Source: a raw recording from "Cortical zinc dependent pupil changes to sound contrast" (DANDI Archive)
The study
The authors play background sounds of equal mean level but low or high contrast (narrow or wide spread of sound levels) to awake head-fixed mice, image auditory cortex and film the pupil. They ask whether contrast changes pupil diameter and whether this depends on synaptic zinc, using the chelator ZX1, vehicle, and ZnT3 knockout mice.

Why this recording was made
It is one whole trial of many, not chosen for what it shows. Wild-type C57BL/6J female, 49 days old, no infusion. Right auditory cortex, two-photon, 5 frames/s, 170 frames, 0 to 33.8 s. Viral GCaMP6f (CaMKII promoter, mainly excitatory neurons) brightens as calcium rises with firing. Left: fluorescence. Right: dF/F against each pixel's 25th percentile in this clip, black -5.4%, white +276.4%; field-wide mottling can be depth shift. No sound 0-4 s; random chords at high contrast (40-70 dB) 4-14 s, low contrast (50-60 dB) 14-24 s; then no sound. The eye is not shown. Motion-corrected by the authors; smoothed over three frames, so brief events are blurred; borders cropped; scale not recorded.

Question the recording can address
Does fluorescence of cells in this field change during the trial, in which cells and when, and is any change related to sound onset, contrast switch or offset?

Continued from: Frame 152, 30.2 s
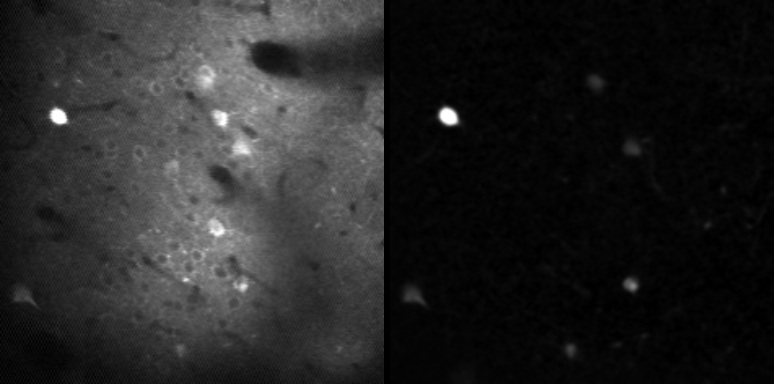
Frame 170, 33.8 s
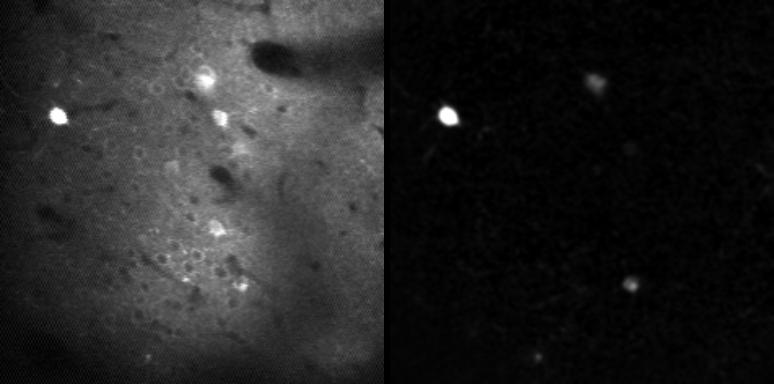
The isolated neuron ends the trial at the top of the dF/F scale, more than five seconds after reaching it. GCaMP6f should clear well within that time after one burst, and this same cell took only a few seconds to fade earlier, so it probably keeps firing, although saturation hides its time course.

The other neurons diverge. The triangular soma fades almost completely by 32.0 s and the strongly labelled neuron falls to about 13%, continuing their decline. The compact fourth neuron brightens with short processes to about 165% at 31.4 to 31.6 s, dips by 32.6 s and partly recovers. Renewed spikes could do this, but fine processes appear across the field at 31.4 s and vanish by 32.0 s, so focus probably contributes. The upper neuron rises at 31.0 s, sags to 37% by 32.4 s, then doubles to nearly 80% by 33.0 s. Vessels and nuclei then match their opening positions, so renewed firing is the likelier cause.

With activity this mixed, and long after offset, nothing here looks tied to sound. The trial as a whole shows no convincing response to onset or contrast switch, and only a possible one to offset. It does not exclude weak responses.

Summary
Excitatory neurons in auditory cortex fire, calcium enters, and GCaMP6f brightens, then dims as calcium clears. Before the chords (0-4 s), a few neurons were active: the isolated neuron stayed near the top of the dF/F scale, a compact fourth neuron rose from 2 s, and a fifth fired a burst at about 3.6 s. During the high-contrast chords these signals decayed smoothly; the isolated neuron halved about every 1.4 s and reached its low level by 12.8-13.6 s. Tissue structure was nearly the same before and after, so this was mainly calcium, not focal drift. Somata stayed quiet through the contrast switch (14 s) and most of the low-contrast chords, while one punctum flickered.

Two new somata and many processes brightened at 24.2-24.4 s, just after sound ended, and the fourth neuron at 24.6-25.0 s. Brightening resumed from 26.0 s with a large focal shift. The isolated, strongly labelled, upper and fourth neurons all rose again between 26 and 29 s, and the isolated neuron stayed at the scale's top from 28.4 to 33.8 s.

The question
Partly. Fluorescence clearly changes in a few neurons, most securely the isolated neuron (high at 0.0 s, low at 13.6 and 25.0 s, saturated at 33.8 s) and the fourth neuron (3.4, 25.0 and 27.8 s). I saw no convincing response to onset; one soma rose from 4.6 s during a slight depth shift. At the switch only the small punctum brightened, at 14.6 s, and it flashed again at 16.4 and 22.2 s. The offset event is a possible response: it begins within about 0.2 s of silence, and the fourth neuron followed while tissue around it held still. In other recordings of this dataset, cells and neuropil or fine processes also brighten at about 24.0-24.4 s. However, the tissue moved here, and sounds can trigger small movements in mice (PMC13326863). The isolated neuron is quieter during most of the sound, so slow suppression is possible, but its recovery begins two to three seconds after offset. One trial, smoothing and a wide display scale leave weak responses untested.

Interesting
1. The isolated, strongly labelled, upper and fourth neurons are active before the sound, low during most of it and active again afterwards. The opening and late planes closely match the middle one, so focus does not explain the pattern. Slow sound suppression, arousal or chance could. The pupil record for this trial was 8-13% wider than before sound from 6 to 24 s and narrowest, 86%, at 26-28 s, so these cells were quieter when the pupil was wider. In other work arousal first depolarises auditory cortex, then hyperpolarises it (PMC5883328). Confidence in the pattern is fairly high, in any cause low. Test with repeated and silent trials and running records.

2. The isolated neuron holds high calcium for over five seconds. Its centre rises later and decays more slowly than its rim, so its nucleus probably contains indicator and lags the cytoplasm. In cultured neurons GCaMP in the nucleus marks cells with disturbed calcium signalling (PMC5904127), so sustained firing and abnormal handling both remain possible. Confidence in sustained calcium is fairly high, in its cause moderate. Test with targeted electrical recording and a nuclear marker.

3. Fine processes appear and vanish together after 24 s, and at 26.0 s raw fluorescence rises about 10% in central and upper tissue but not around the ring-rich cluster. Movement, with or without firing, could explain this. I am fairly confident that depth shift contributes, and unsure about firing. Test with fast volumetric imaging, a red structural marker and body video.

